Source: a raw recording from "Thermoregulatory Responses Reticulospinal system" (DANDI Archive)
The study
The authors image hindbrain and midbrain of head-fixed, tail-free larval zebrafish while a laser warms them along a random, slowly varying temperature wave. The collection was made to ask how neurons there encode temperature and swimming, including reticulospinal cells, which carry motor commands to the spinal cord.

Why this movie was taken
It is one plane from one of several fish, not chosen for its content. The larva is 6 days old, mitfa -/-; elavl3-H2B:GCaMP6s +/-. Two-photon, one horizontal plane, tail end up. Left: green is nuclear GCaMP6s, slowly brighter with calcium; magenta is a still red-channel image (Texas Red dextran backfill plus background speckle), so it cannot change. Right: GCaMP6s rise above each pixel's 30th percentile, scaled by photon noise. 0 to 490.3 s, 168 frames, each averaging 7 raw frames (about 2.9 s); pixels 1.04 µm. Temperature climbs from 22.7 to about 26 °C in the first 40 s, then varies between about 25 and 28 °C, highest near 270-282 s. Tail movements: 23, 79, 140, 142, 264, 271, 272, 409 s; weak ones may be missed. No motion or bleaching correction was added; focus drift or movement can mimic activity, and fine flicker is noise.

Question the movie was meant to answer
Does nuclear calcium in this plane change with temperature or around tail movements, and if so, in which places and when?

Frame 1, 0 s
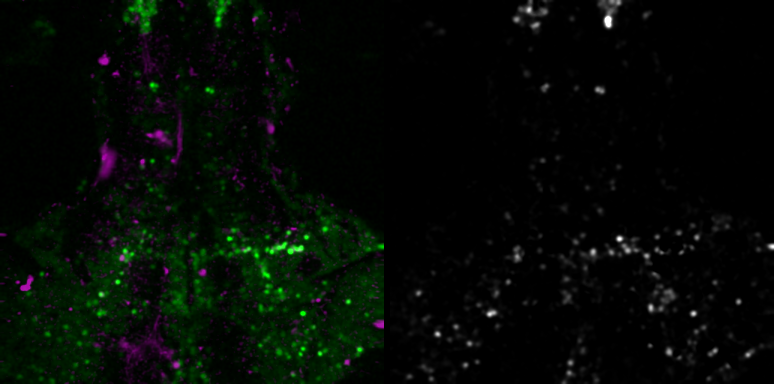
This plane cuts horizontally through the brain of a 6-day larva, from the narrow caudal hindbrain toward the broader rostral hindbrain and midbrain. Nearly all neurons carry GCaMP6s in their nuclei, so each bright dot is probably one cell. Because calcium must reach the nucleus and clears slowly there, brightness summarizes firing over several seconds. Reticulospinal neurons, some perhaps among the dextran-filled profiles, carry motor commands from here to the spinal cord. In other larval zebrafish work, heat signals from trigeminal sensory neurons reach hindbrain circuits that adjust swimming. The experiment asks which cells here follow temperature and which follow tail movements.

The fish is now near 22.7 °C, before most of the warming and 23 s before the first detected movement. Calcium is already above baseline in scattered rostral nuclei on both sides, in a transverse row with a cluster beside it, stronger on one side, and in paired caudal groups. The middle hindbrain is mostly quiet. These cells may be cool-active, spontaneously active, or responding to the onset of laser scanning; early bleaching or drift could also raise this first frame above baseline. The one-sidedness may simply reflect a tilted plane. Whether these nuclei dim during warming will help separate the explanations.

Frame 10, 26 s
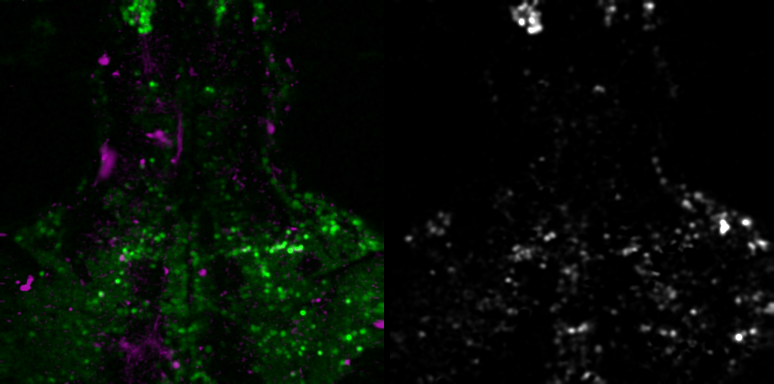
Two responses emerge as the fish warms. One caudal hindbrain cluster gains nuclear calcium progressively from about 6 s, already much brighter by 18 s, before the tail movement, so swimming did not trigger its rise; warmth-driven input is a candidate. Its partner across the midline drops sharply from its initial peak by 6 s, then partly recovers and holds as warming continues. Both groups are therefore raised before the swim, but one climbs much further.

Around the movement at 23 s, a broader set of neurons brightens together: lateral rostral hindbrain cells and a file along its edge, mainly on one side, fainter cells opposite, and midline and rostral groups. Most stay bright at 26 s, as slow nuclear calcium would. This fits motor commands or sensory feedback reaching many regions, but temperature is rising too, and a movement-induced focus shift could add to the abrupt change. Later movements at steadier temperature can separate these.

Much of the initial rostral activity faded by 6 s, early in the warming, favouring a scan-onset response or settling over cool-active neurons.

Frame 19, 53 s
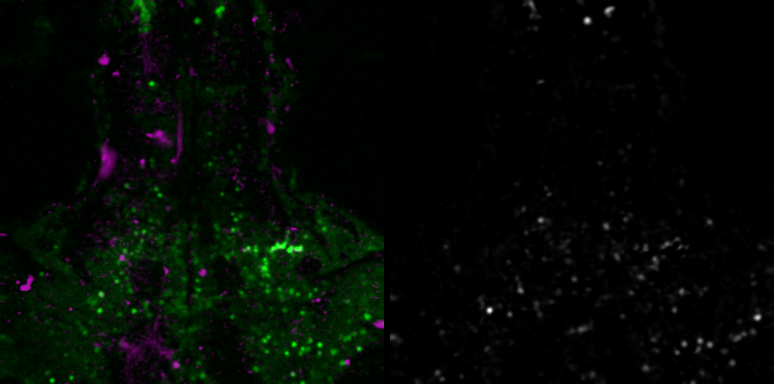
The burst around the 23 s movement ends quickly. Lateral rostral hindbrain cells and the edge file are already dimmer at 29 s and nearly silent by 35 s, although the fish is still warming, so their firing was brief and more plausibly linked to movement than to warmth level.

Other cells behave differently. The caudal cluster loses more than half its nuclear calcium signal by 32 s, then stays moderately raised until 50 s, and its partner stays raised too. A transverse band of rostral hindbrain cells, distinct from the bright row, peaks at 29-32 s and remains up through 44 s. All are at or approaching baseline by 53-56 s, just as the temperature stops climbing near 26 °C and begins to fall. This outlasts the swim by far and fits a drive by warming rate better than by warmth level.

Two groups fire without a detected movement: a far-lateral site bright at 35-41 s, and a one-sided rostrolateral cluster that recruits neighbours at 41-44 s, then fades. The latter could be a spontaneous local assembly, perhaps tectal, or a delayed thermal response.

From 50 to 53 s separate nuclei, including a rostral row, appear as cooling starts. They may be cooling-active cells, but the tissue, displaced slightly since about 26 s, is also settling back, so focus shift could reveal them.

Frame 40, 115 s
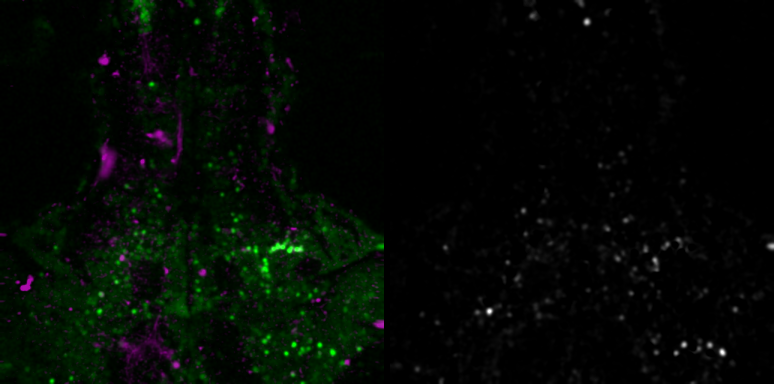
A second movement-linked burst supports the reading of the first. At 73 s the rostral hindbrain is nearly quiet; from 79 to 82 s, with the tail movement at 79 s, calcium rises in the lateral rostral hindbrain on both sides, by a similar fraction of baseline, and in the edge file, midline and rostral cells, the transverse band and the caudal groups. Motor commands or sensory feedback explain the lobes and edge file best, because they rise within one frame and most of their signal is gone by 94 s. The fish also warms from about 25.8 to 26.4 °C just then, so the band and caudal groups, already warming suspects, could be driven by either. An abrupt tissue shift accompanies the movement, but the transverse row keeps its position while lateral nuclei brighten.

A far-lateral site brightens with this burst at 82 s and outlasts it, staying bright through 106 s and mostly fading by 109 s. If it is the site seen at 35-41 s, it may also depend on movement, so calling it movement-independent was premature. It is elongated, so it may not be a single nucleus.

From about 85 s, as the fish cools again, the nuclei seen at 53 s come back, including the rostral row and a caudal cell, and are still lit at 115 s. Their return with cooling could mean cooling-active neurons or a focal plane that drifts with temperature; both times the warmed groups fall as these appear.

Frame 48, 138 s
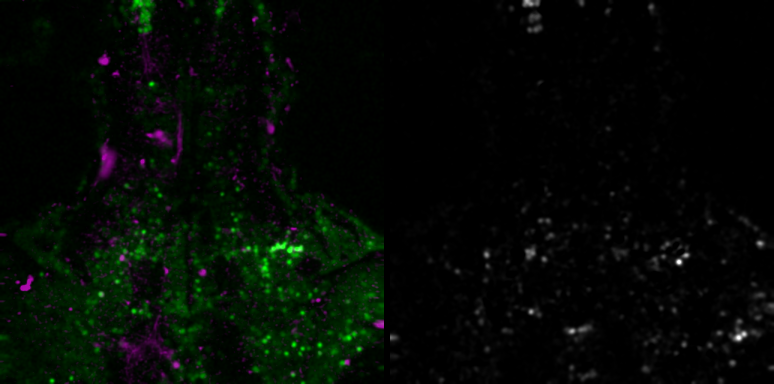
Neurons now respond while the fish warms steeply, with no detected tail movement: the last was at 79 s and the next comes at 140 s. Temperature climbs from about 25.1 °C at 115 s to 26.9 °C at 132 s. The hindbrain is nearly quiet at 117 s. By 123 s, caudal groups on both sides and the transverse band of rostral cells have gained nuclear calcium, and they peak at 126-132 s, then decline as temperature levels off. These are the cells that rose during the first warming, which strengthens the case for drive by rising temperature rather than by swimming.

The lateral hindbrain lobes rise only weakly on the edge-file side, less than half as much as at 26 or 82 s, and hardly at all opposite; no abrupt tissue shift accompanies the event. A missed swim is therefore a poor explanation, although a weak attempted swim, perhaps itself evoked by warming, remains possible.

A far-lateral rostrolateral cluster on the edge-file side brightens at 126-129 s and fades by 135-138 s, probably another local assembly.

The separate nuclei lit during cooling go dark by 123 s, opposite to the warmed groups. Cooling-active cells would do this, but so would a focal plane that follows temperature, and crescents beside the transverse row at 135-138 s do suggest some shift, leaving the bright nucleus there uncertain.

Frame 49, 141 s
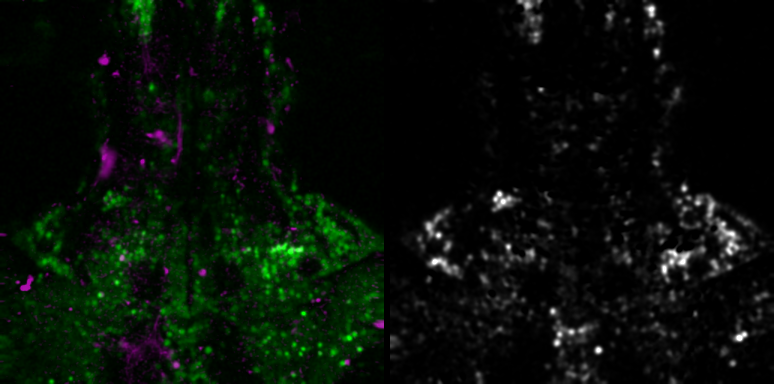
The tail movement at 140 s coincides with the widest and most bilateral burst so far. Nuclei throughout the lateral lobes of the rostral hindbrain brighten within one frame on both sides, more extensively on the side with the edge file, and a compact group nearer the midline joins on the opposite side. Caudal groups and a lateral caudal file brighten too, while the middle hindbrain responds weakly. Slow temperature variation cannot easily explain so abrupt a rise. Motor-command copies or sensory feedback probably recruit these neurons. The lobes may be lateral cerebellum, whose granule cells respond broadly to swimming in other larval zebrafish work.

Not all of this is calcium: the caudal cells blur, irregular gaps open beside the transverse row, and its isolated bright nucleus disappears, all suggesting displacement or a focus change. A far-lateral rostral pair nevertheless stays in place and bright, so sideways displacement there is small. Persistence in the lobes after movement ends would favour real firing.

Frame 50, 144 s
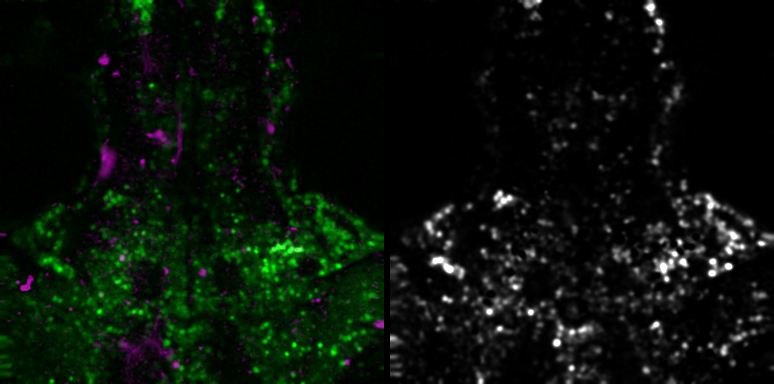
The lateral rostral hindbrain lobes keep their high nuclear calcium on both sides, meeting the persistence test set at 141 s and favouring real firing. A second tail movement at 142 s falls inside this interval, though, so slow decay from the first bout and renewed motor or sensory drive cannot be separated. On the side opposite the edge file, the compact group stays bright in place and nuclei along the lobe's rostral margin brighten further.

Signal also appears in many scattered nuclei between the lobes and into the midbrain, while the middle hindbrain gains little. Successive swims may recruit this wider population with a delay. However, many appear abruptly as sharp dots, the far-lateral rostral pair gives way to a string of nuclei, and one caudal group drops quickly while its opposite lateral file stays bright. Because the compact group and transverse row barely shift sideways, a change in depth or tilt probably contributes, making the lobes the safer evidence of movement-related activity.

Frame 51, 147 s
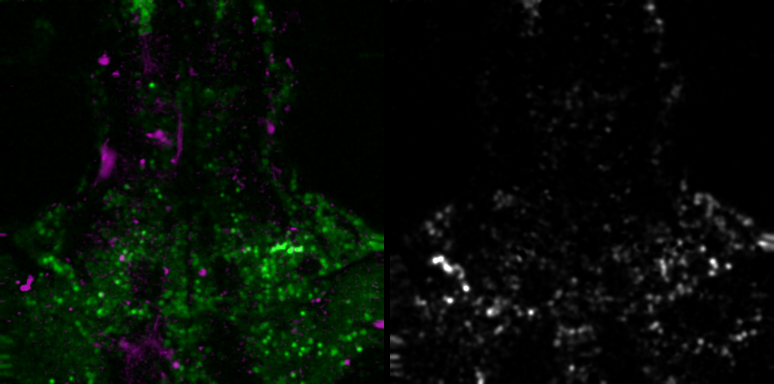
The movement-linked burst is collapsing 5 s after the last detected tail movement. Both lateral lobes of the rostral hindbrain lose about half of their nuclear calcium signal, the compact group opposite the edge file loses still more, and the caudal lateral file and the scattered nuclei toward the midbrain drop as well. No new motor or sensory drive seems to be sustaining them. The lobes also halved within one frame after the 26 and 82 s peaks, so this is their usual clearance after a brief drive, and it argues against warmth level as its cause.

The string of nuclei along the rostral lobe margin, opposite the edge file, stays bright and lengthens toward the midline. A few nuclei at the matching margin on the other side also outlast their neighbours. These cells may fire longer or clear calcium more slowly.

The transverse row sharpens in raw fluorescence while its activity signal becomes a narrow crescent, so the tissue is still settling after the jump at 141 s. Some of the 144 s brightness, especially among the scattered sharp nuclei, was therefore probably displacement, but the speed of the fall alone does not show that.

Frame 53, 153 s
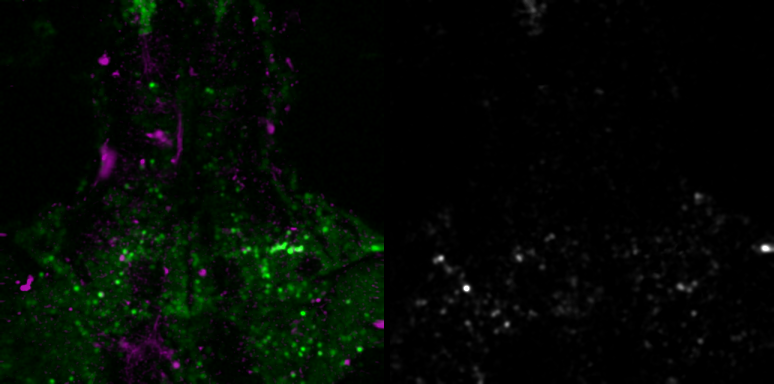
The movement-linked burst is nearly over. About 11 s after the last detected tail movement, nuclear calcium in both lateral lobes has faded to scattered weak nuclei, and the caudal lateral file has gone quiet. Without renewed drive, these neurons are probably clearing calcium, though tissue settling may speed the apparent loss.

The string along the rostral lobe margin now breaks up cell by cell. Most of its nuclei dim through 150 s, while the one at its medial end stays bright in the same place. A sideways shift would not do this, so that neuron probably fired longer or clears calcium more slowly, although a slight change in depth could still contribute.

On the edge-file side, a far-lateral site, already bright with the burst at 144 s, simply outlasts it: its signal stays roughly level while everything else declines and its shape changes from a streaked pair to one compact spot. After the 79 s movement, too, it rose with the burst and lasted longer, so prolonged firing or slow clearance suits it better than delayed recruitment. Displaced tissue holding a bright structure in focus would look similar.

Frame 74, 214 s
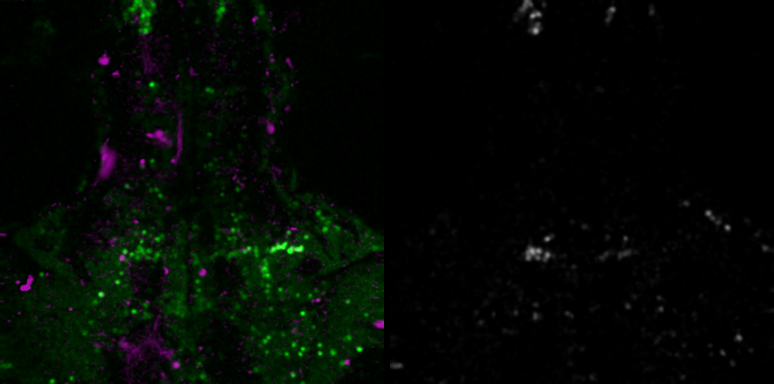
With no tail movement detected since 142 s, the lateral lobes fall quiet, as expected if movement drove them. The far-lateral site is also dark by 164 s. Smaller groups now take turns: rostrolateral nuclei on the edge-file side at 164 s, some active through 194 s, then a marginal group opposite at 182 s. These may be spontaneous assemblies or thermal responses.

One neuron just lateral to the transverse row fires most clearly. Its nuclear calcium is slightly raised from 176 s, intense at 191-197 s and nearly gone by 206 s, while the row beside it stays in place. A focus change is therefore unlikely. It fires during a long cooling, but so briefly that one cannot call it a cooling response.

The caudal groups and transverse band follow temperature again without a swim. The band and one caudal group rise to 170 s as the fish warms to 27.3 °C, and they fall below their usual level while it cools to 25.1 °C by 206 s. When warming resumes they are bright together at 214 s, with a short edge-file string, as at 123-132 s, while both lobes stay low. Drive by rising temperature is now the best reading; an attempted swim is less likely. Separate nuclei, including the caudal cell and one in the opposite midbrain, show the reverse: lit during the cooling, dark by 211 s. Streaks along the band leave a small temperature-linked focus shift possible.

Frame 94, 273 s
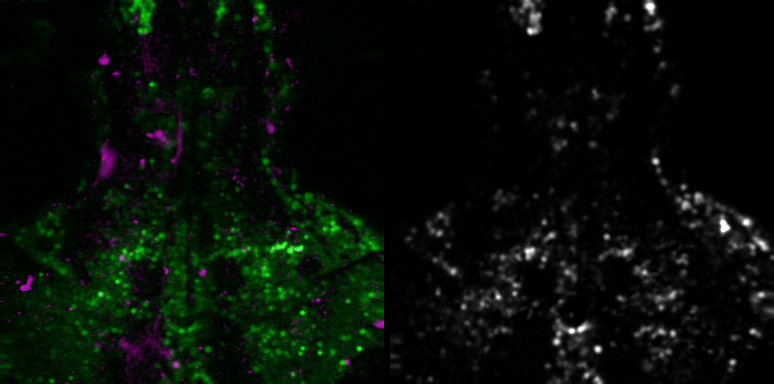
Two distinct kinds of activity appear. First, without a detected movement, a compact rostrolateral assembly on the edge-file side fires: it ignites at 241 s, tens of neighbouring nuclei are intensely bright at 244 s and nearly all are dark by 252 s. The rest of the plane stays mostly quiet and in place, so displacement cannot explain it. It resembles the 41-44 s cluster and is probably a spontaneous tectal assembly, with recurrent excitation recruiting neighbours; a brief visual or thermal trigger remains possible.

Second, warming and swimming overlap. Caudal groups and the transverse band start to rise at 258-261 s, before any detected movement, as temperature climbs from 25.8 toward 28 °C, repeating their response to earlier warmings. The edge file and lateral lobe then brighten modestly at 264 s, with faint signal opposite, and more at 267 s. By 273 s, after the movements at 271 and 272 s, both lobes, caudal groups, the lateral caudal file and a rostral midline group are strong, and middle-hindbrain nuclei join more clearly than in most earlier bursts. Closely spaced swims probably sum their drive, while the strong caudal and band signals probably add a warming response; steep heating may also have provoked the swims. Curved streaks near the transverse row show that displacement contributes there.

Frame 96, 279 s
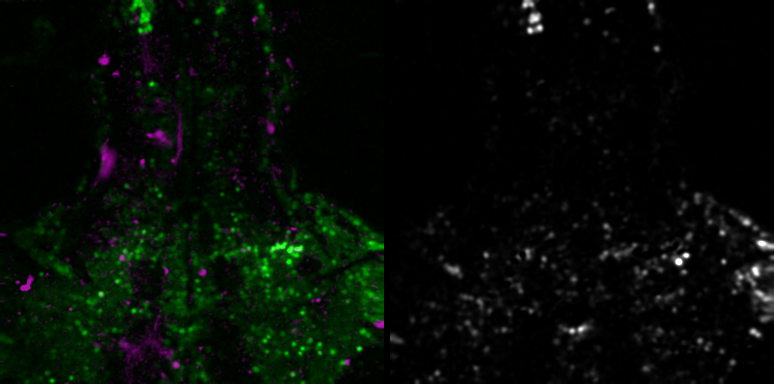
Movement-linked activity drains away although the fish is still near its warmest. By 276 s, the middle hindbrain and edge file have lost most of their nuclear calcium signal, and both lateral lobes keep fading through 279 s. Firing in these cells therefore does not simply track warmth level, and their drive probably ended with the swims at 271 and 272 s. The earlier idea that heat raises swimming is not excluded, but heat alone does not sustain these cells.

The transverse band behaves differently: it is still at its peak at 276 s, then falls sharply at 279 s, when temperature turns down from 28.1 °C. As after earlier warmings, it follows the rise rather than the level. The caudal groups separate again: one stays bright while its partner dims, suggesting longer firing or slower calcium clearance. Separate nuclei that lit during earlier coolings begin to return at 279 s.

On the edge-file side, the far-lateral site, climbing since the 264 s movement, and streaked tissue beside it are brighter at 279 s. They outlast the lobes, but the streaks beside a darkening cleft make tissue displacement a serious alternative to prolonged firing. Two nuclei beside the transverse row light up at 276 s and hold position, but nearby crescents leave their firing uncertain.

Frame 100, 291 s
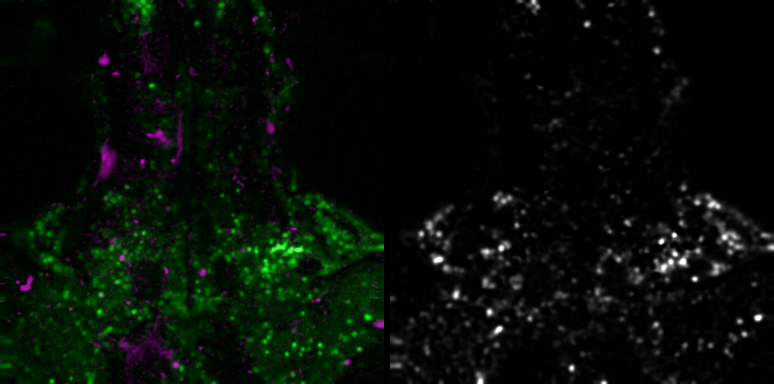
The lateral rostral hindbrain lobes fire again on both sides, with no movement detected since 272 s. They were nearly silent at 285 s and only faint at 288 s on the edge-file side, so their sharp rise in nuclear calcium at 291 s is a new event, not lingering signal from those swims. The pattern is that of a swim: both lobes and the compact group opposite the edge file jump in one frame, as at 141 s. The tissue also lurches in the same direction as at 79 and 141 s, by a smaller amount, which slow drift would not do. A tail movement missed by the detector is therefore probable. The caudal groups and transverse band, by contrast, barely rejoin: the fish is cooling steeply from 28 to about 26 °C, which is when they have fallen silent before. Many nuclei beside the transverse row brighten too, but crescents and a blurred row leave displacement as a contributor to the size of the change.

In the rostrolateral midbrain, separate nuclei emerge from 282 to 288 s and persist. Several lit during earlier coolings, so they may be cooling-active, or revealed by a focal plane that drifts with temperature.

The far-lateral cluster smears into parallel streaks at 282 s and then shrinks, so much of its brightness at 279 s was probably displacement.

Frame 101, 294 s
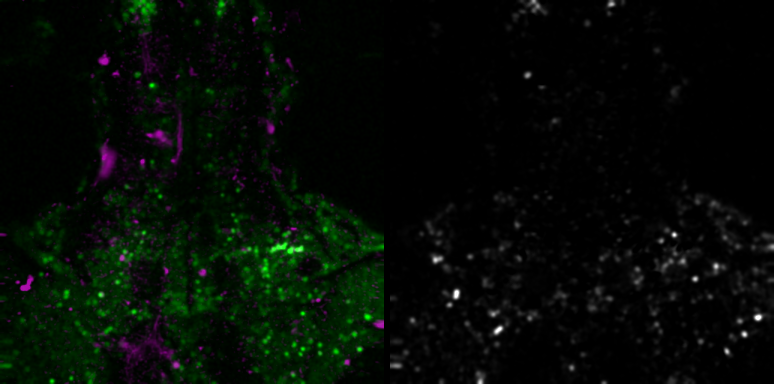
The lateral hindbrain lobes lose more than half of their raised signal on both sides within one frame, along with the nuclei beside the transverse row. The drive behind the 291 s rise was therefore very brief, as expected for a single swim or attempted swim. The lobes fell almost as steeply from 144 to 147 s, and the tissue has only partly returned from its lurch at 291 s, so falling calcium probably explains much of the loss. Settling tissue adds to it: the transverse row looks sharper again, and individual caudal nuclei swap, one appearing while others vanish.

The rostrolateral midbrain nuclei behave differently. Beyond the lobe, several keep their positions and stay bright while the hindbrain fades, and a few on the opposite side also persist or strengthen. They do not share the lobes' time course. Sustained firing, perhaps related to falling temperature, is possible, since the fish has cooled by nearly 2 °C since 279 s, but slow depth drift would also keep them bright.

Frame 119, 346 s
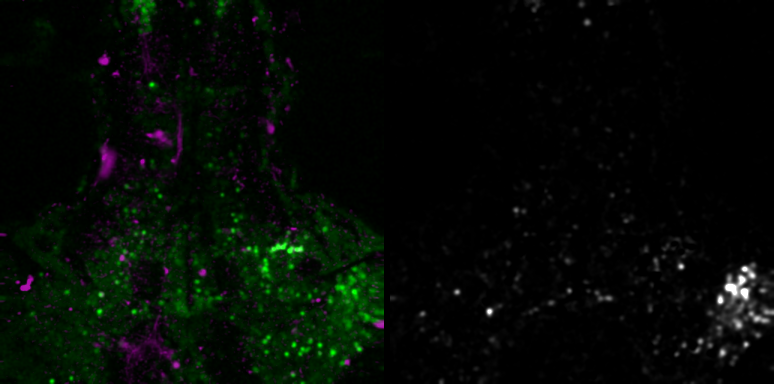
A compact rostrolateral midbrain assembly on the edge-file side fires intensely after a long lull. Between 302 and 338 s nearly every region is quiet, including the lateral lobes. By 346 s tens of neighbouring nuclei carry high calcium, brightest at the caudal end of the cluster and weaker rostrally. The lobes stay nearly silent, no movement is detected and the tissue does not lurch, so a swim command is an unlikely trigger. This resembles the bursts at 41-44 and 244 s, and its recurrence strengthens the case for a local, probably tectal, assembly recruited by recurrent excitation. Comparable assemblies recur spontaneously in the larval tectum in other work (PMC8075578). A visual trigger is still possible; a thermal one is less consistent, because the bursts began during slow warming at 41 s, at a turn to cooling at 241-244 s and in cooling now.

Fainter nuclei across the midline and on the opposite side also brighten. Some are among those lit during earlier coolings, but new crescents around the transverse row suggest some tissue shift, so these are less certain.

The rostrolateral nuclei still bright at 294 s were mostly dim by 302 s, by when the fall in temperature had stopped, so a link to cooling, or to cooling-driven focus drift, stays open.

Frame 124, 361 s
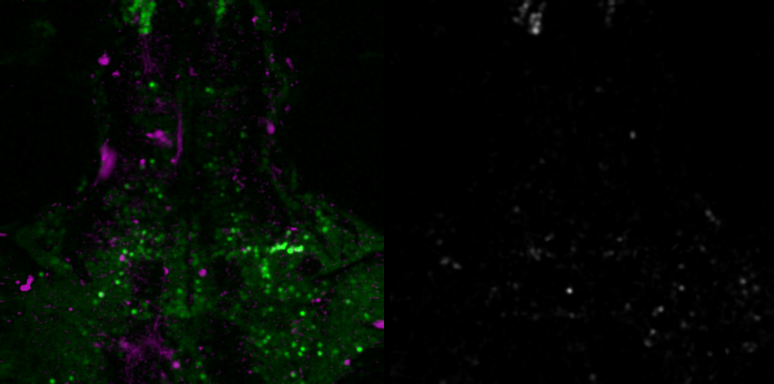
The rostrolateral midbrain assembly completes a full cycle of recruitment and decay without a detected movement. Activity that was strongest caudally at 346 s fills the rostral part by 349 s, stays high at 352 s, then fades over about 9 s as nuclear calcium clears. A short row of nuclei near the caudal end is among the last to dim, at 355-358 s, so those cells probably fired longest. The lateral hindbrain lobes stay quiet and the transverse row holds its place, favouring local recurrent excitation over a swim command or displacement.

One neuron beside the transverse row joins in, peaking at 349-352 s and fading by 361 s. It may receive input from the assembly, though coincidence is possible. Most faint nuclei and crescents of 346 s vanish by 349 s, so many were probably displacement.

The caudal groups diverge: the edge-file side is brightest at 349-352 s, then fades, while its partner rises through 358-361 s. The partner's rise comes as the fish starts to warm again from 25.5 °C, as in earlier warmings. The first peak comes during cooling and does not fit that pattern; these cells lie at the imaged edge, where a small shift could mimic it.

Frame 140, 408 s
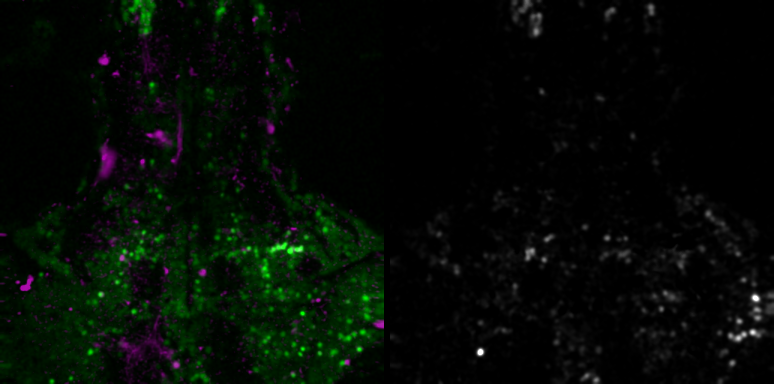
The plane moves through several kinds of activity. During a lull, one middle-hindbrain neuron on the edge-file side fires alone. Its nuclear calcium, already rising before 361 s, climbs steeply from 367 s, is most intense at 382-388 s and is nearly gone by 408 s, without changing place while its neighbours stay dark. So slow a rise and fall suggests sustained firing. It peaks near a temperature minimum, but did not fire at the deeper one near 206 s, so temperature is a doubtful cause.

With no movement detected, the rostrolateral midbrain assembly then ignites at 390 s. Tens of nuclei are bright at 393 s. The most caudal fade by 399 s, while activity moves laterally and stays strong through 402 s, before a marginal set is left at 408 s. A small group at the opposite lateral margin lights briefly at 396 s. This recurrence fits a self-recruiting, probably tectal, assembly, though lateral streaks at 399 s make the apparent spread partly suspect. A single midbrain nucleus opposite becomes intense from 402 s.

At 408 s, around the movement at 409 s, the lateral lobes, edge file and transverse band brighten modestly. Movement drive is likely for the lobes, although crescents remain near the transverse row. The caudal groups rise from 388 s and the band from 402 s, as temperature climbs from 25.6 to about 27 °C, so this swim did not start their rise; warming is the likelier cause.

